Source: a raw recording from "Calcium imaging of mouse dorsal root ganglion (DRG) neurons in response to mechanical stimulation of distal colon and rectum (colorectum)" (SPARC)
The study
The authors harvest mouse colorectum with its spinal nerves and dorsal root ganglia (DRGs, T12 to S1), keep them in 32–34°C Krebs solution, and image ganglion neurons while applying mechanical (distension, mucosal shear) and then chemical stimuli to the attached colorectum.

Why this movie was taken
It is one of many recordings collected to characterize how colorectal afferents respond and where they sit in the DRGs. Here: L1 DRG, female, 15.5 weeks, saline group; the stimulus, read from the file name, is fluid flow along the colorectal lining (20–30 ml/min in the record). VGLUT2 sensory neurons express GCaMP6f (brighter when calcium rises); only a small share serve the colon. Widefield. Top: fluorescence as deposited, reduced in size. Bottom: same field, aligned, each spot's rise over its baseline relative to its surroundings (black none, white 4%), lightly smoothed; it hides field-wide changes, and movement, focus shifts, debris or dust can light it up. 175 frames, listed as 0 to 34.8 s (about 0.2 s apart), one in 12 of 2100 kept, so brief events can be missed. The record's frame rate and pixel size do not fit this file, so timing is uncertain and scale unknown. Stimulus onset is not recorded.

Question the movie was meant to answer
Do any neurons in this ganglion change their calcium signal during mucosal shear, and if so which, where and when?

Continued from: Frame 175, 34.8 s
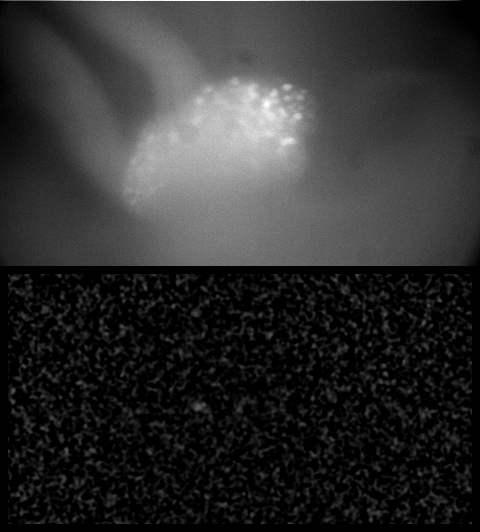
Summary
Sensory neurons in the L1 DRG send axons to peripheral tissues. Spikes that invade the soma open voltage-gated calcium channels, so GCaMP6f brightens until pumps and buffers clear the calcium. Here most somata stayed at baseline, while a handful of probable neurons, mostly in the trunk half, showed small rises of about 1–5%.

The ganglion shifted slightly at about 5.2 s and returned by about 27.2 s while dust stayed fixed; this probably marks the flow. Before it, a margin soma (1.4 s), a neighbour toward the trunk-end tip (2.4 s) and a trunk-end cell (3.8–6.4 s) were already weakly active. During it, the second candidate at the trunk-side margin fired in bouts (6.8–10, 18.6–22 and 25–27 s). The margin soma gave large transients (peaks 11.6 and 16.6 s), the tip-ward cell burst at 15.6 and 19.2 s, and a deep cell was raised from about 10 to 17 s. After it, the tip-ward cell burst again (28.0 and 33.4 s) and a body neuron, raised since 22.4 s, stayed raised to the end. A partner near the earlier deep cell was clearest at 31.6 s. The bright far-end somata stayed quiet, apart from one doubtful spot beside them after 32.6 s.

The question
Yes, a few neurons probably change their calcium, but only one is a good candidate for a shear response. The second candidate at the trunk-side margin was silent before the ganglion shifted, rose about 1.5 s later, fired in three spells and was silent after the tissue returned. At the same site in another flow recording and two distension recordings of this ganglion, signal was also absent before the stimulus and began about 1–1.5 s after it. It was quiet there during the largest displacement, so movement alone does not explain it.

The others do not follow the flow: the tip-ward cell burst before, during and after; the margin soma was active before, though its largest bouts came during flow; the body neuron's rise outlasted it. These look like spontaneous or only partly flow-modulated discharge. Flow onset is inferred, not recorded, the baseline is only about 5 s, and the likely responder was silent from about 10 to 18 s of probable flow. Shear is therefore plausible for one cell, unproven for any. Brief events and field-wide changes could be missed.

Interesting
1. The likeliest shear responder also fired during distension. A review lists afferents answering both stretch and mucosal stroking as pelvic, not splanchnic [PMC6288476], yet this is a thoracolumbar ganglion. It may be a mucosal, serosal or mesenteric afferent excited by any tug on the gut wall. Moderate confidence in the stimulus link, low in the class. Test: repeat timed flow and distension with local mucosal stroking and stretch, then cut the mesentery's attachments.

2. The body neuron's signal rose at about 22.4 s and stayed raised for over seven seconds after flow seemed to stop. It could be slow spontaneous firing, delayed excitation by gut mediators, or slow focus drift. Moderate confidence in the rise, low in a cause. Test: record for minutes without flow, with focus stabilized and the colonic nerve blocked.

3. The faint 0.0 s spot, which disappeared too quickly for ordinary clearance, lies at the strongest margin neuron's site, which brightened again at 1.4 s. That cell was probably active before flow and fired harder during it, either by chance or because shear adds to its own bursting. Low to moderate confidence. Test: analyse all 2100 frames at this site, and compare its bout sizes over many flow and no-flow periods.

